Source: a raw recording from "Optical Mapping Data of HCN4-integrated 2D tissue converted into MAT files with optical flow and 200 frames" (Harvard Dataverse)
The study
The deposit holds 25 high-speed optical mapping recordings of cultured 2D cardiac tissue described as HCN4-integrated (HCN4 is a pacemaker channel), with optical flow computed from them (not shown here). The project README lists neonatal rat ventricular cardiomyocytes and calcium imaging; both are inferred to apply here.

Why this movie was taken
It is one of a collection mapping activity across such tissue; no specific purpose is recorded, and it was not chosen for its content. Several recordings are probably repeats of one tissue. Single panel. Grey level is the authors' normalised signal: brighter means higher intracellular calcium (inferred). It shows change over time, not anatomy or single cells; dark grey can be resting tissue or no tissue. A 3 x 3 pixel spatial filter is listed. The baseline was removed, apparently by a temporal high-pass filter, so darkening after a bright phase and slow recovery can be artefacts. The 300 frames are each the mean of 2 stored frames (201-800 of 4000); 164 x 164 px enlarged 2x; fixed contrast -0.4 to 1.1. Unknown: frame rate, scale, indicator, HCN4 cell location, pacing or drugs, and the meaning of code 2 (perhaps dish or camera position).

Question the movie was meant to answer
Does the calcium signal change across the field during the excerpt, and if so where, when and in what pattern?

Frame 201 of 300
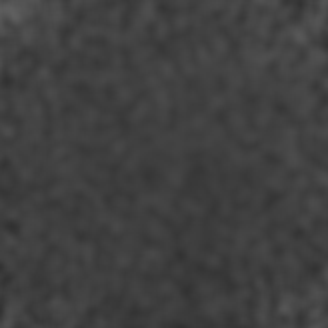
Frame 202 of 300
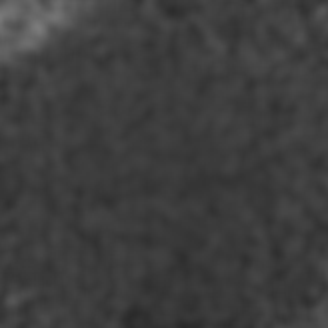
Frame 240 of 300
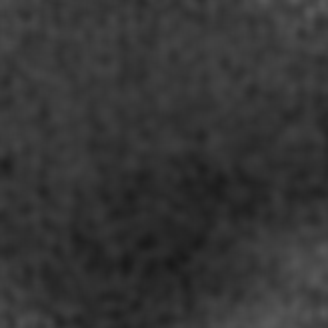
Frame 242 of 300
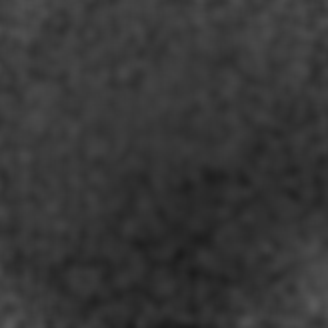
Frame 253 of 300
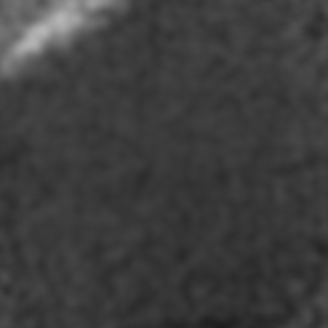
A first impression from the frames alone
One beat enters about nine frames early after three steady cycles, by the same route. Seen: entry at frames 23, 82, 142 and 201-202 gives cycles of 59-60 frames, but a bright slanted band is already present at 253, a cycle of about 50. The opening tail matches frames 60-62, so the cycle before the excerpt was probably also about 59. The shortening is present at the point of entry, so it arose upstream, in the source or in the path into view. Entry site and slant are unchanged. Inference: a single premature beat, a step to a faster rate, a variable (possibly HCN4-assisted) pacemaker, a changed pacing protocol or a shortened circuit outside the view all fit. The excerpt ends before the next beat, which would help separate them.

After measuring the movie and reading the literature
One heart-tissue beat arrives early by same path
In a sheet of cultured heart cells beating very regularly, the last recorded beat (one of five) came about 15% too soon, followed the usual path and crossed the view about 3% more slowly, which points to a genuine early beat rather than missing frames; its cause is unknown.

What caused this early beat is untested: the excerpt ends before the next beat, the source lies outside the view, no stimulation log exists, and the evidence is one event.

This sheet of cultured heart cells is crossed by calcium waves that enter at the upper left and leave at the lower right. Three intervals are nearly identical (59.49, 59.76 and 59.55 frames); the fourth is 50.54. The first reader's observation is correct: 1 of 4 intervals is short, and 1075 of 1078 usable sites show it. At entry the last interval is about 50.1 frames. The opening tail fits an earlier beat about 59 frames before beat 1.

The main technical worry was missing frames, because a file join may fall at stored frame 700, two display frames before entry. Two results argue against it. The previous beat, still recovering in the lower right, keeps its normal phase on both sides; a nine-frame skip fits worse, and an artificial skip was detected, though not sized correctly. Also, the early wave itself travels differently: it crosses in 24.3-24.5 frames, against 23.6-23.75 for the other four, by three timing methods. The delay builds along the path, 0.0285 frame per frame of latency (95% 0.0266-0.0305), against nearly zero for the steady intervals. A splice cannot do that, nor can averaging frames in pairs.

Tissue excited before full recovery normally conducts more slowly (established knowledge), so the slowing suits a premature wave (inference). Other measurements do not fit that rule simply: in recording 1226 transit rises slightly as intervals lengthen, and 1222 conducts faster than 1218 at the same interval. Rate is not the only influence on speed.

Entry angle is unchanged within one degree, so the change arose upstream, as the first reader said. Three other recordings share the activation map and show 0 of 14 early intervals, but they are repeats of one preparation. Two of them drift in rate, which suggests a spontaneous driver (inference); one programmed stimulus, off-screen re-entry or a nearby second focus remain possible. No wave has entered by frame 300, which excludes an immediate jump to the 37-38 frame rhythm of 1226 but does not separate a lone premature beat from a step to about 50 frames.

Irregular intervals in spontaneously active neonatal rat monolayers are well documented: PMC4452796 is the nearest paper opened, with PMC9541716. No paper linked to the deposit was found. What is new is only this instance. HCN4 is not implicated by any measurement. Entry times from stored frames 801-4000 would settle the open question.

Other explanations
1. Lost or spliced frames near stored frame 700: about 3%. For: 700 is a possible join of half-overlapping windows. Against: the previous tail keeps normal phase across it and a splice would not slow the following wave.
2. Programmed early stimulus or changed pacing: about 15%. For: no protocol recorded; an electrode would also fix the route; 1214 itself varies by only 0.27 frame. Against: drifting intervals in 1218 and 1226, which do not exclude one stimulus here.
3. Off-screen re-entry whose circuit shortened once: about 12%. For: stable period, one direction of entry, and 37-38 frame cycles in 1226. Against: nothing direct; no circuit or returning wave is visible.
4. Step to a faster rate: within the best explanation. An immediate step to the 37-38 frame rate is excluded (no entry by frame 300); a step to about 50 is not.
5. A second focus near the usual one: possible. Entry angle agrees within 1 degree, but the source cannot be located.

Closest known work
Nearest: PMC4452796 (passages opened), Fluo-4 mapping of neonatal rat cardiomyocyte monolayers. Same: spontaneous activity from restricted sites, interbeat-interval variability (median SD 0.19-0.29 s), bursts and pauses, and stable re-entry. Differs: substrate study, no HCN4 transfer; the passages read do not analyse a single early beat on an unchanged path.
PMC9541716 (passages opened): murine ventricular cultures on electrode arrays. Same: spontaneous interval excursions with activation-direction (slowness) tracking. Differs: electrodes, long recordings, no calcium maps.
PMC6337610 (passages opened): HCN4-expressing progenitor cells with neonatal rat ventricular tissue. Same: HCN4-driven pacing; Methods allow for irregular spontaneous activity. Differs: averages cycle length in the passages read.
PMC5830425 (abstract only): HCN4 overexpression reduced heart-rate variability in mice; lead only.
PMC5877903 (abstract only): simulated automaticity in heterogeneous monolayers; lead only.
PMC1853135 (Ponard 2007): could not be opened; known as cited in PMC4452796.
Left as new: only this instance, with its timing and small slowing measured site by site.

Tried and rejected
Frame differences around frame 250 are smooth. Single-frame phase matching was noisy in flat diastole and was replaced by windowed matching with a control beat and a synthetic drop; the drop was detected but not sized correctly.
Projection, averaging and excerpting: averaging stored frames in pairs limits timing to a fraction of a frame and cannot make a 9-frame advance; a temporal baseline filter could alter levels, so timing was repeated with a local threshold and maximum slope, with the same result; enlarging and spatial smoothing affect all beats alike; joining is addressed by the phase test. Excerpting does hide the next beat.
Against my reading: the 1226 and 1222 transit times do not follow simple restitution; amplitude was already falling over beats 1-4; interval 3 has a tiny slope of opposite sign (-0.003, confidence interval excluding zero), ten times smaller than interval 4. Shorter transients in beat 5 at single ROIs were not borne out (field median 4.25 versus 4.19 frames), so no duration claim is made. My earlier comparison of the advance with an SD from three intervals was dropped.

